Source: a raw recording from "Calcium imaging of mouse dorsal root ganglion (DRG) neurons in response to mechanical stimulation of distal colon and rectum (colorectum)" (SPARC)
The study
The authors image dorsal root ganglia (DRGs) ex vivo, still connected to the colorectum, while applying mechanical stimuli (distension, mucosal shear) and then chemical stimuli to the gut, to characterise the sensory neurons serving it and map where they lie across ganglia.

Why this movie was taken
It is one of many recordings, by mouse, ganglion and stimulus. It shows the L1 DRG of mouse 20200110 (male, 14.8 weeks, saline group). The stimulus, inferred from the file name, is probably graded colorectal distension (steps from 15 to 60 mmHg); onset times are not recorded. VGLUT2 sensory neurons express the calcium indicator GCaMP6f (brighter when calcium rises); only a small share of a ganglion's neurons serve the colon. Top: widefield fluorescence, reduced in size. Bottom: same field, aligned, each spot's rise over its baseline relative to its surroundings (black none, white 4%), lightly smoothed in space and time. It hides field-wide changes; focus shifts, movement or debris can light it up, and rings or crescents are probably dust. 175 frames over about 35 s (timing from this mouse's other recordings), about 0.2 s apart; one in 12 frames kept, so brief events may be missed. Scale unknown.

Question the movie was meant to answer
Do any neurons in this ganglion change their calcium signal during the recording, and if so where and when?

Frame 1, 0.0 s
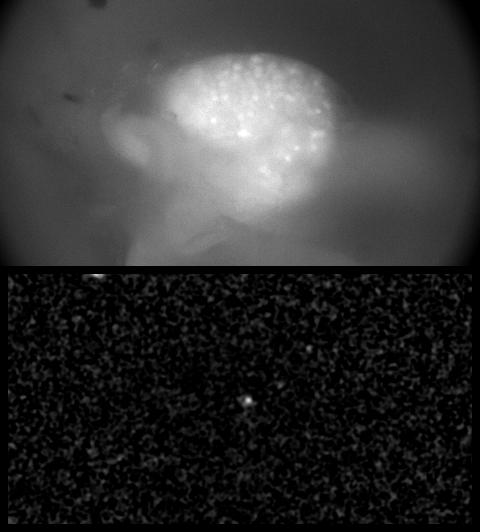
The L1 dorsal root ganglion holds the cell bodies of sensory neurons whose peripheral axons reach the body wall and viscera, while their central axons enter the spinal cord. The ganglion is the bright oval, its rounded somata crowding the upper and right margins, with paler nerve or root tissue continuing from it. In colonic afferents, stretch of the gut wall opens mechanosensitive channels at the endings. If spikes reach the soma, they open voltage-gated calcium channels there, and GCaMP6f reports the calcium that enters. Distension, the probable stimulus, asks which few of these VGLUT2 neurons serve the colon and at what load they fire.

Most somata are probably at rest now: they differ in brightness, but this probably reflects indicator level, resting calcium and depth rather than firing. One exception stands out. A central neuron, on the flank of the ganglion's brightest soma or just beside it, is above its own baseline relative to its surroundings; the bright soma's core is saturated, so whether it shares the signal cannot be read. Two fainter spots lie between this cell and the upper right margin. These neurons may be spontaneously active or still clearing calcium from earlier firing; bleaching or a slight focus shift could also make an early frame look raised. Without an onset time, none of the signals can be tied to the gut. The bright patch at the field's upper edge overlies dark debris outside the ganglion, so it is not neuronal.

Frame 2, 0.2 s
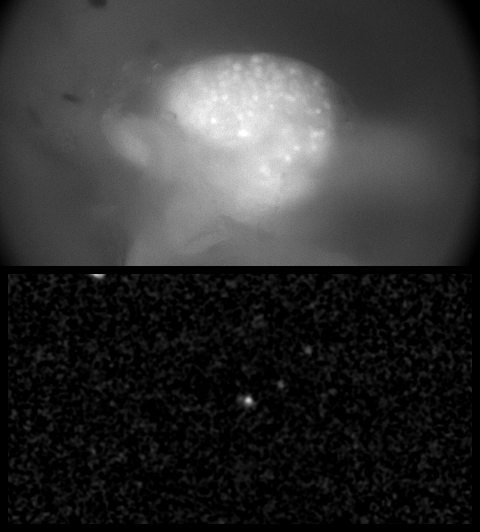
The ganglion shows no clear new response over this fifth of a second. The central neuron stays above its baseline at about the same level, and the weaker signal among the somata toward the upper right margin persists, perhaps slightly dimmer. Between them, a third small spot, already faintly present at the start, now stands out better. Because the surrounding flicker has also fallen, this probably reflects cleaner averaging rather than a neuron beginning to fire.

Steady signals are compatible with lingering calcium: somatic GCaMP6f signals generally take longer than this to decay, as pumps and mitochondria clear calcium and the indicator releases it. Smoothing over time also makes adjacent frames alike, so persistence here cannot separate continued firing from slow clearance, bleaching or a small focus change. The rest of the ganglion shows no coordinated recruitment of neurons, and nothing yet identifies a distension response.

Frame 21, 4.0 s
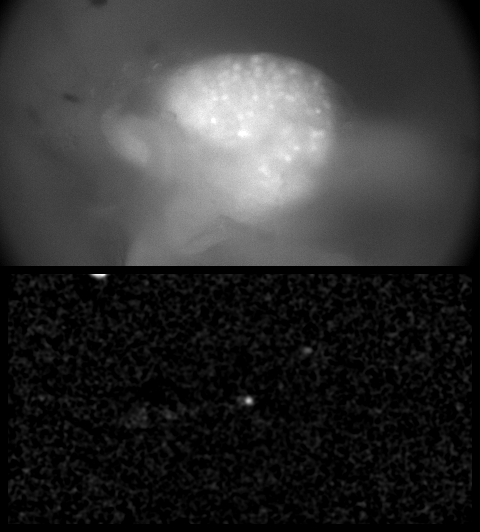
One small neuron or neuron-sized spot, between the central cell and the upper right margin, goes through a brief calcium rise and fall. Already somewhat raised at the start, it climbs from about 1.2 s to nearly double that level at 1.6 to 1.8 s, weakens by 2.8 s and is nearly lost in the background by 4.0 s. This is probably a few spikes whose calcium was then cleared: in DRG somata GCaMP6f usually returns to baseline within 1 to 2 s [PMC6513768]. The ganglion keeps still over these four seconds, so movement does not explain it, although a focus change is not excluded.

The central signal barely declines over nearly four seconds. That is too long for one burst being cleared, and leaves continued firing or a steady optical offset. The upper right spot also persists.

At 4.0 s, faint, diffuse patches appear over the pale tissue beside the ganglion while the debris signal strengthens. This points to the tissue beginning to move, perhaps tugged from the gut, rather than to firing. A distension step could do that, but no group of neurons is recruited with it.

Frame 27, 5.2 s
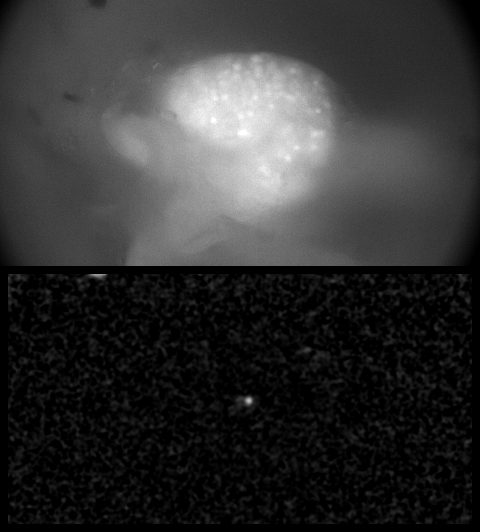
The ganglion comes to rest in a slightly displaced position, with the central neuron as its clearest signal. The neuron-sized spot near the upper right margin holds until about 4.2 s and then loses roughly half its signal by 5.6 s, so at 5.2 s it is fading but not yet gone. Calcium clearance after firing slows could take about this long. The diffuse patches over the pale tissue beside the ganglion disappear sooner, by about 4.6 s, as the tissue finishes moving; it stays where it has moved rather than relaxing back. The spot's decline begins with this shift and outlasts it, so a small change in position or focus may contribute.

The central signal hardly changes while the tissue moves. This makes that displacement an unlikely source, and leaves sustained firing with raised calcium, or a steady offset from slow drift or bleaching. No further neurons are recruited, so a distension response remains unsupported, even though a sustained displacement is what an inflated gut might produce.

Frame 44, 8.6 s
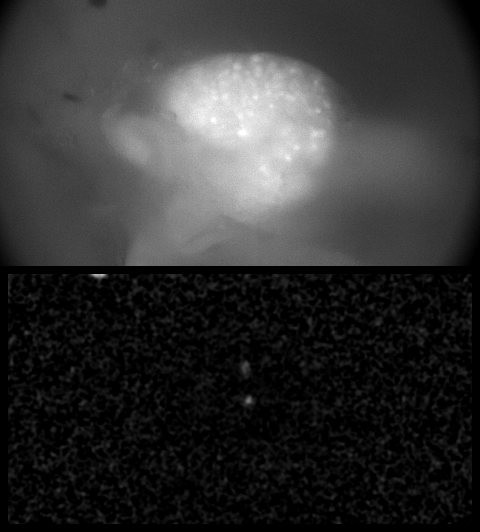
A second neuron, or a close pair, probably begins to fire among the somata between the central cell and the ganglion's upper margin. Its signal first stands out at about 8.0 s and is stronger and slightly elongated by 8.6 s. A rise over at least half a second fits calcium building up over several spikes, although temporal smoothing also slows the apparent onset. The diffuse patches that accompanied the earlier displacement do not return, which favours calcium entry. The rise is still small, however, and the debris signal persists, so a local focus shift is possible.

Meanwhile the central signal dims gradually from about 5.8 s, without vanishing. The neuron is probably firing less, letting pumps lower its calcium, though slow drift or bleaching could do the same. Opposite changes in two nearby cells argue against one shared brightness shift. With only one new site and no known stimulus onset, this could be spontaneous activity or an early distension response.

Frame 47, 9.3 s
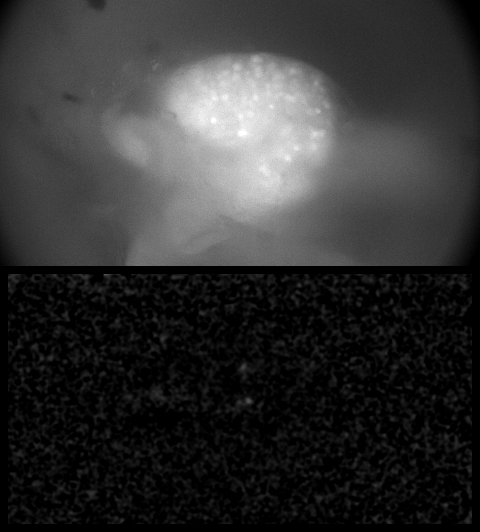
The ganglion probably shifts back, and this, more than any change in firing, dominates the interval. Between 8.9 and 9.1 s the tissue jumps and the signal at the debris collapses. A diffuse patch with a darker band beside it then appears over the pale tissue at the ganglion's edge nearest the side lobe. A paired gain and loss there fits a tissue edge being displaced rather than calcium entering neurons. The shift comes about 5 s after the one at 4.0 s and its patch has the opposite arrangement, so the tissue may have been held displaced in between. Earlier work in this kind of preparation used distension steps of 5 s each [PMC6513768], so the pair could mark one step going on and off, though nothing here records pressure.

The second neuron or pair and the central neuron both step down slightly as the tissue moves, remaining visible at 9.3 s. Calcium clearance after a short burst could fade the second site this fast, and the central cell was already declining. However, simultaneous dimming during movement makes a shared focus or position change at least as likely, and leaves the burst I proposed at 8.6 s less certain. No further neurons are recruited as the tissue shifts.

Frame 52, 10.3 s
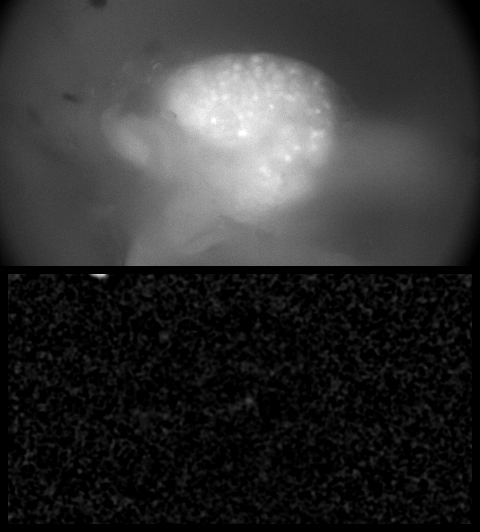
The second neuron or pair, between the central cell and the ganglion's upper margin, returns towards baseline: its signal holds weakly until about 9.7 s and sinks to the edge of the flicker by 9.9 to 10.3 s. The ganglion itself now keeps still in the position it took at 9.1 s, and the patch and darker band at its edge fade as the movement ends. Because the site goes on dimming without further movement, a short burst followed by calcium clearance, lasting about 2 s in all, is somewhat more likely than I allowed at 9.3 s. The debris signal recovers while the ganglion stays put, so it is a poor guide to ganglion movement.

The central neuron outlasts it, weakening smoothly to about a third of its starting level by 10.3 s. It is probably firing less and clearing calcium, though slow drift or bleaching could also return it to baseline. No other neurons are recruited, so a distension response still lacks support.

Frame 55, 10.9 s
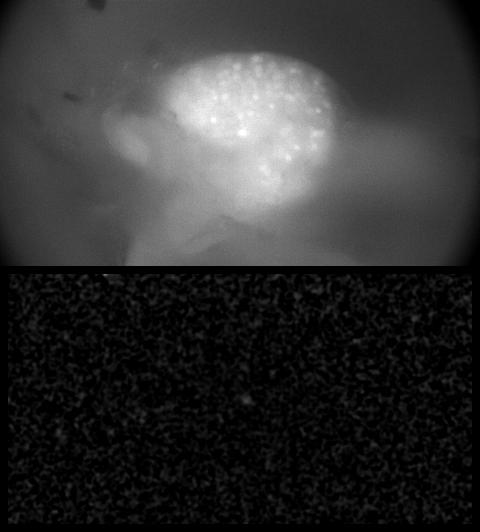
The ganglion and the tissue at its side lobe are displaced again. A patch of gain with a dark band beside it appears at 10.5 s, holds at 10.7 s and is gone by 10.9 s. Neurons filling with calcium would not produce such a paired gain and loss, and their signal would rarely clear this abruptly. The arrangement is the reverse of the one at 9.3 s, with gain now where the dark band had been, and matches the patches at 4.0 s. The tissue thus seems to move one way at 4.0 s, return at 9.1 s and move the first way again at 10.5 s. About 5 s out and 1.4 s back would suit a 5 s distension step, a pause and the next step, though bath flow or another rhythmic pull is not excluded.

The central neuron keeps a faint signal throughout, not clearly rising, so its calcium may remain a little raised. The second site stays at the edge of the flicker through this movement, which modestly favours its earlier signal being a burst. No new neurons are recruited by the shift, as a strongly driven ganglion would show.

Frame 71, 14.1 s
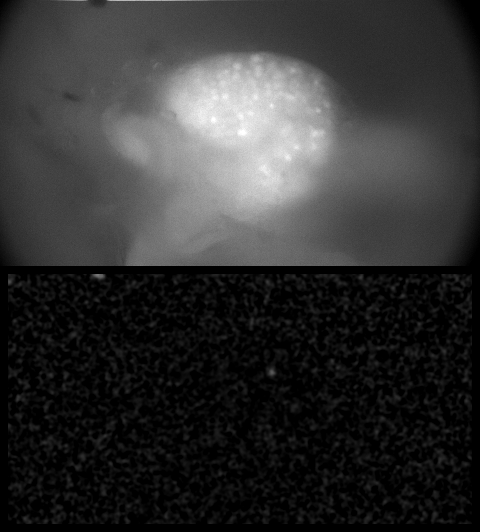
A small neuron between the central cell and the upper right margin probably fires, while the central neuron returns to baseline. The small neuron's signal is faint at 11.5 s, at the flicker from 12.5 to 13.5 s, then distinct by 14.1 s. It lies on one side of a small bright soma, and is a different cell from the one that rose near 2 s, which sat about two cell widths deeper and stays silent. Such low, irregular signals suit a neuron whose few spikes open calcium channels and whose pumps clear the calcium between bursts; the 11.5 s trace alone would be too weak to count.

The ganglion drifts only slightly after settling at about 11 s, comparably bright neighbouring somata stay dark and the paired tissue-edge patch is absent, which favours calcium over movement.

The central signal fades into the flicker between about 11.5 and 13 s. Its decline since about 6 s has been smooth, with only small steps when the tissue jumped, which fits firing that dwindles and calcium that clears better than it fits displacement; bleaching remains possible. With only one isolated cell active, distension-evoked recruitment remains unsupported.

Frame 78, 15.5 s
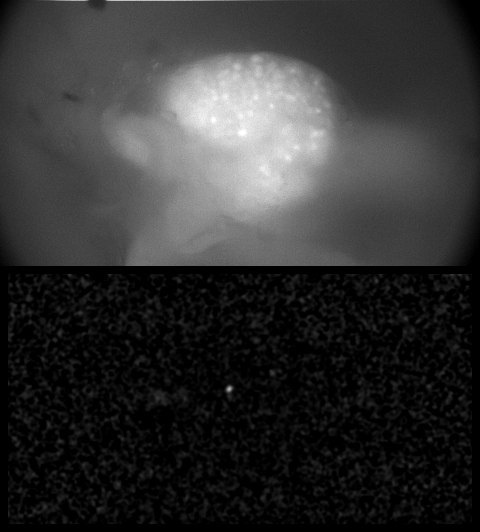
A previously quiet neuron near the ganglion's centre, lying between two of the brightest somata, probably fires a burst. Its signal is faint at 14.5 s, clear by 14.9 s, strongest around 15.1 to 15.3 s and still high at 15.5 s. A climb over more than half a second fits calcium from successive spikes adding up faster than pumps remove it, though smoothing stretches the onset. This is one of the clearest calcium rises so far: it reaches about 3% over its surroundings, is compact, lies on no obviously bright soma, and the bright cells beside it, which a focus shift should affect most, stay dark. It is a separate cell from the earlier central one, two to three cell widths away.

The small neuron that fired at 14.1 s persists to 14.5 s and is nearly gone by 14.9 s, as calcium clearance predicts.

The tissue-edge patch and darker band return at 15.5 s, arranged as at 9.3 s, as the debris signal disappears. This looks like the tissue moving back 5 s after its shift at 10.5 s, and it follows the rise, so it is unlikely to have caused it. If these movements mark distension, the neuron fired only about 4 s into the step, which is late for a direct response. Two cells active in succession do not establish one.

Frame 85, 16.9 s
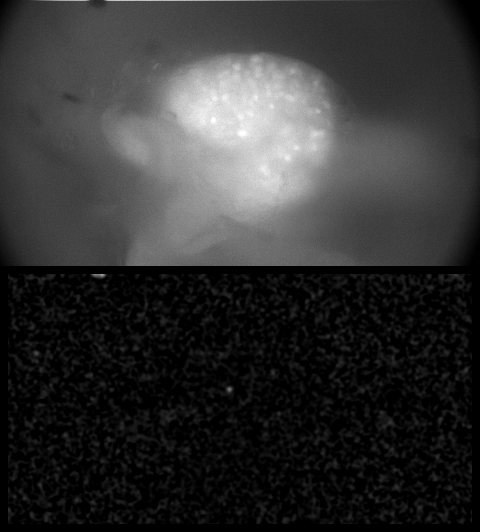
The neuron between two of the brightest somata near the ganglion's centre lets its calcium fall. Its signal drops from about 15.7 s to roughly half its peak by 16.5 s, then holds there to 16.9 s. A fast rise followed by slower decline fits firing that slows while pumps and mitochondria clear calcium and GCaMP6f releases it. Because GCaMP6f in such somata usually returns to baseline in 1 to 2 s [PMC6513768], the steady remainder more likely means a few further spikes than one long tail.

Meanwhile the tissue at the side lobe completes the return movement that began at 15.5 s: the patch and dark band strengthen at 15.7 to 15.9 s, persist at 16.1 s and are gone by 16.5 s. The neuron's signal began before this movement and outlasts it, which strengthens the calcium reading. Its decline does coincide with the movement, however, which would be expected either if the gut had been released or if position affected the signal. The small neuron active at 14.1 s shows only traces near the flicker. No further cell is clearly recruited, so this still looks like isolated activity.

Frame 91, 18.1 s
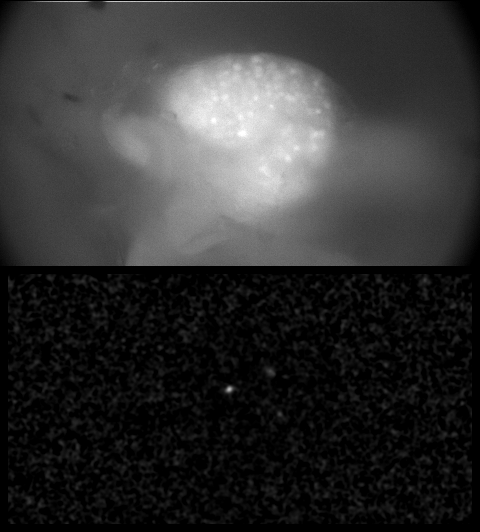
The neuron between two of the brightest somata near the ganglion's centre fires again after its lull. Its signal is lowest at about 16.9 to 17.1 s, then climbs steadily from 17.3 s to its brightest level of this interval at 18.1 s. Calcium building up over most of a second, on top of what was not yet cleared, fits renewed spiking.

The small neuron between it and the upper right margin, active near 14 s, joins from about 17.7 s, though its signal is weaker and rather diffuse. A third spot deeper in the ganglion is just beginning to lift out of the flicker at 18.1 s.

At 17.1 s the side-lobe tissue makes the same shift as at 4.0 and 10.5 s, again about 6.5 s after the last. Its patch is gone by 17.5 s but the ganglion stays in the new position while all three signals grow, so the growth is not a by-product of the jump itself. If this is the third of a series of distension steps, these cells rise within about a second of it, which is the closest match to a stimulus so far. The two earlier shifts brought no such prompt rise, though, so a higher threshold, coupling within the ganglion and chance all remain open.

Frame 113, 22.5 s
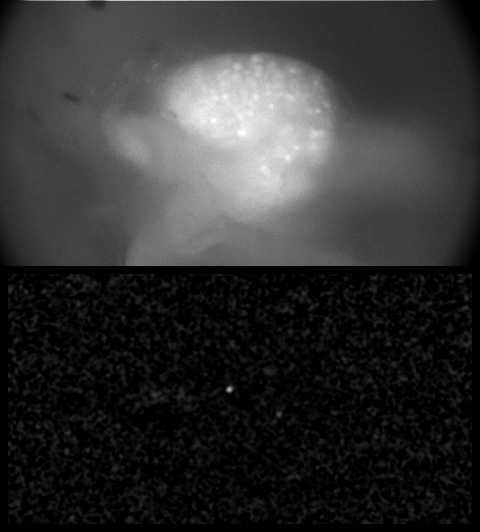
The neuron between two of the brightest somata stays active for most of this interval, keeping its calcium above baseline. Its signal dips to about half at 19.1 to 19.3 s, recovers by 20.3 s, reaches its highest level so far near 20.9 s, then declines to 22.1 s. Renewed spikes adding calcium faster than pumps remove it would explain the recovery. The ganglion holds nearly still from 17.5 to 21.9 s, so movement does not account for these changes.

The deeper neuron now counts as a third active cell. It rises abruptly from 18.1 to 18.9 s, stays raised, and peaks again near 20.9 s together with the first. The small neuron toward the upper right margin instead peaks at about 19.1 s, during the first cell's dip, and fades to a trace by about 22 s, as a short burst followed by clearance would.

At 22.1 s the side-lobe tissue moves back, 5 s after its shift at 17.1 s, with the patch still visible at 22.5 s. If that was a distension step, three neurons were active during it, which makes colonic input plausible for some of them. Their mixed timing, and a partial decline that starts a second before the tissue returns, argue against a simple common response.

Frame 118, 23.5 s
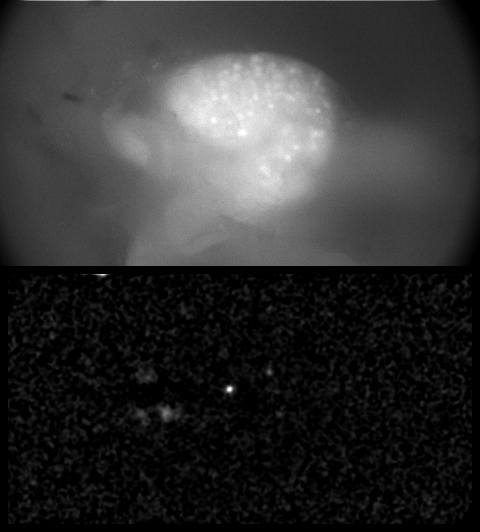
The neuron between two of the brightest somata fires more strongly again, its calcium climbing from 22.7 s to its highest level of the recording so far by about 23.3 s and staying there at 23.5 s. A plateau suggests that spikes are adding calcium about as fast as pumps remove it. The rise comes while the side-lobe tissue is quiet, its earlier patch having faded by 22.9 s, so neither the movement nor whatever causes it triggers this burst.

The small neuron toward the upper right margin also rises from 22.9 s, then weakens slightly by 23.5 s, probably after fewer spikes. The two cells also overlapped near 18 s, so a shared input is possible, but their different decay and small number leave chance open. The deeper neuron weakens but remains a little raised.

At 23.5 s the side-lobe tissue shifts with gain where the dark band had been, as at 4.0, 10.5 and 17.1 s, and more strongly than before. It is the fourth such shift at intervals of about 6.5 s, which suits a series of four distension steps of growing pressure like those used in earlier work [PMC6513768]. Both cells had risen before it, so neither burst is a response to this step.

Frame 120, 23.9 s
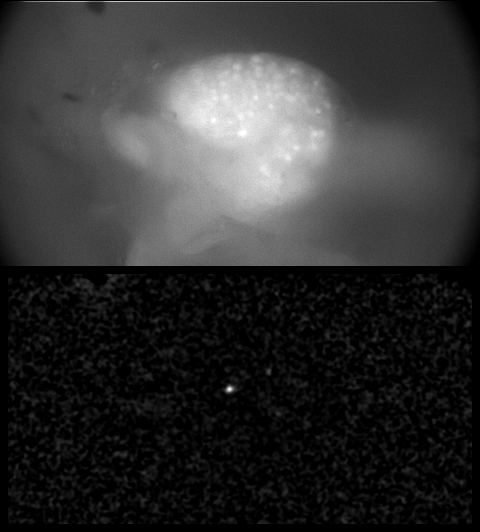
The neuron between two of the brightest somata begins to lower its calcium, its signal falling by about a quarter between 23.5 and 23.9 s while remaining compact and well above baseline. Firing that slows while pumps clear calcium would do this. The decline comes just after the side-lobe tissue's strong shift, whose patches weaken by 23.7 s and are almost gone at 23.9 s, so a small change in position may contribute. The fading of the patches means the movement is over rather than undone: the ganglion itself keeps its new position.

The small neuron toward the upper right margin fades by about a third over the same time, probably as pumps clear calcium from its weaker burst. The deeper neuron stays slightly raised. No other neuron clearly joins in the first half second after this shift, so if it is the strongest distension step, it brings no prompt, wide recruitment.

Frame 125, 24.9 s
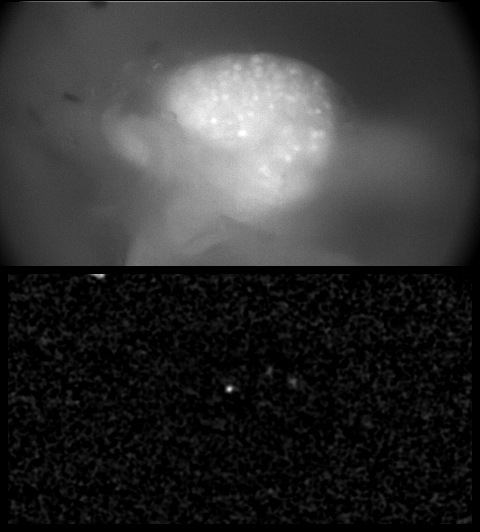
A further neuron probably begins to fire among the somata toward the ganglion's right margin, beyond the small neuron already active. Its signal is faint at about 24.3 s, distinct by 24.7 s and near its local peak at 24.9 s, as spikes adding calcium would produce. It is broader and weaker than the burst cell's signal, which could mean a deeper, out-of-focus soma. It is not the cell whose signal faded after 5 s, which lay nearer the upper margin, several cell widths away.

The neuron between two of the brightest somata stops declining at about 24.3 s and brightens again to 24.9 s, so it has resumed spiking on top of calcium not yet cleared. The small neuron also holds or strengthens a little. Three neurons thus rise together about a second after the tissue shift of 23.5 s, while the ganglion keeps its new position and no tissue-edge patch is present. That favours calcium and makes a shared gut input more plausible, if the shift marks a distension step. Most somata stay quiet, however, and two of these cells were already active before the shift.

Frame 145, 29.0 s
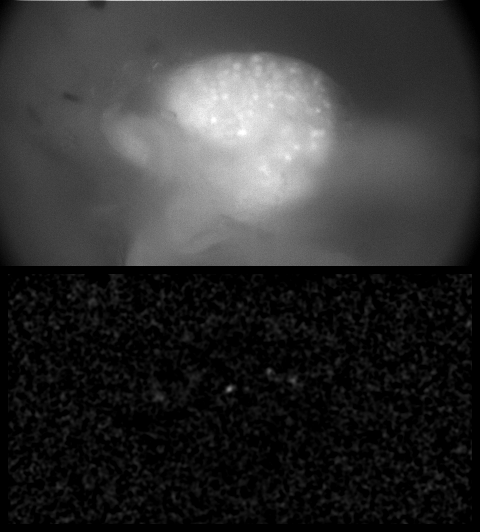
Three neurons dim and then recover at nearly the same time, so they either share an input or are being moved in and out of focus together. The neuron between two of the brightest somata peaks at about 25.0 s and declines steadily to its lowest level near 27.7 s, without reaching baseline. The neuron toward the right margin fades over the same seconds and is lost in the flicker by about 26.8 s; the small neuron lasts to about 27.4 s. These staggered declines suit bursts of different lengths followed by calcium clearance.

The right-margin and small neurons return by 28.2 s, and the burst cell climbs from about 28.2 to 29.0 s. Renewed spiking would explain this, and the repeated overlap strengthens the case for shared input.

A diffuse patch covers the ganglion's end nearest the side lobe at about 26 s and again from 27.2 to 28.8 s, probably a tilt, focus change or shifted dust shadow, though out-of-focus deep activity is possible. At 28.9 to 29.0 s the tissue moves back, a little over 5 s after its shift at 23.5 s, and the debris signal vanishes. The recoveries begin before that return, so release of the gut does not explain them, though small movements from 28.2 s may contribute. No wider recruitment appears.

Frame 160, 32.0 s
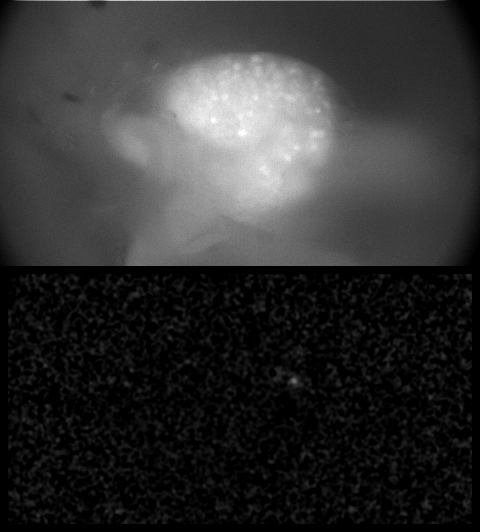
The active neurons uncouple. The burst cell between two of the brightest somata holds to about 29.5 s, dims by 30.0 s and is almost at the flicker by about 31.5 s, as expected if it stops firing and pumps clear its calcium. The neuron toward the right margin does the opposite: after a slight dip at 29.4 s its signal strengthens by 30.0 to 30.6 s and stays compact and high to 32.0 s, probably because continued spikes offset clearance. The side-lobe patch and dark band last only to 29.4 s and the ganglion is then still, so movement cannot explain this sustained rise. It also continues after the tissue has returned, so it does not track the displacement. These opposite courses weaken the shared-input idea from 29.0 s.

The small neuron brightens to 30.0 s and then falls fast. By 32.0 s its whole bright soma is darker than before, with no matching gain of similar size beside it and no shift of its neighbours. This is probably calcium dropping below a level that earlier firing had kept up. A weaker signal beside it, starting at about 29.6 s and still present, is probably a neighbouring cell. Most somata remain quiet, so distension recruitment is still unproven.

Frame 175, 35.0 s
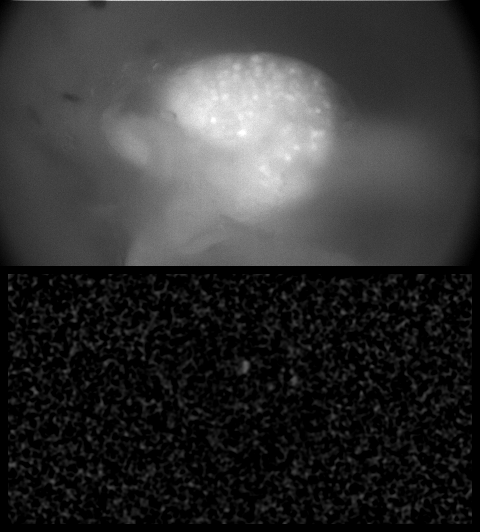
A neuron, or close pair, between the central cell and the ganglion's upper margin probably fires again. Its signal appears by 33.4 s, strengthens to 34.6 s and is still at its highest as the recording ends. This is the site whose brief rise I proposed near 8.6 s. Its return while the tissue is still supports a real, intermittent calcium response at both times.

The burst cell between two of the brightest somata makes one more small rise, peaking at 33.0 s at about a third of its best level, and then fades. The neuron toward the right margin holds to about 33.0 s and then loses about a third of its signal, remaining clearly raised, as slower firing would allow. The signal beside the small neuron flickers weakly until 34.6 s. The small neuron's own soma continues to dim until about 34.5 s, ending roughly 5% below its level of the preceding twenty seconds. That is one of the largest changes in the recording, and probably means a cell that had been firing steadily falls silent and clears its calcium.

Over the recording, a few neurons probably fire in staggered, repeated bursts while most stay quiet. All of this last activity comes after the tissue shifts have stopped, so it looks more like ongoing firing than a direct response to distension, though sparse or delayed colonic input cannot be excluded.

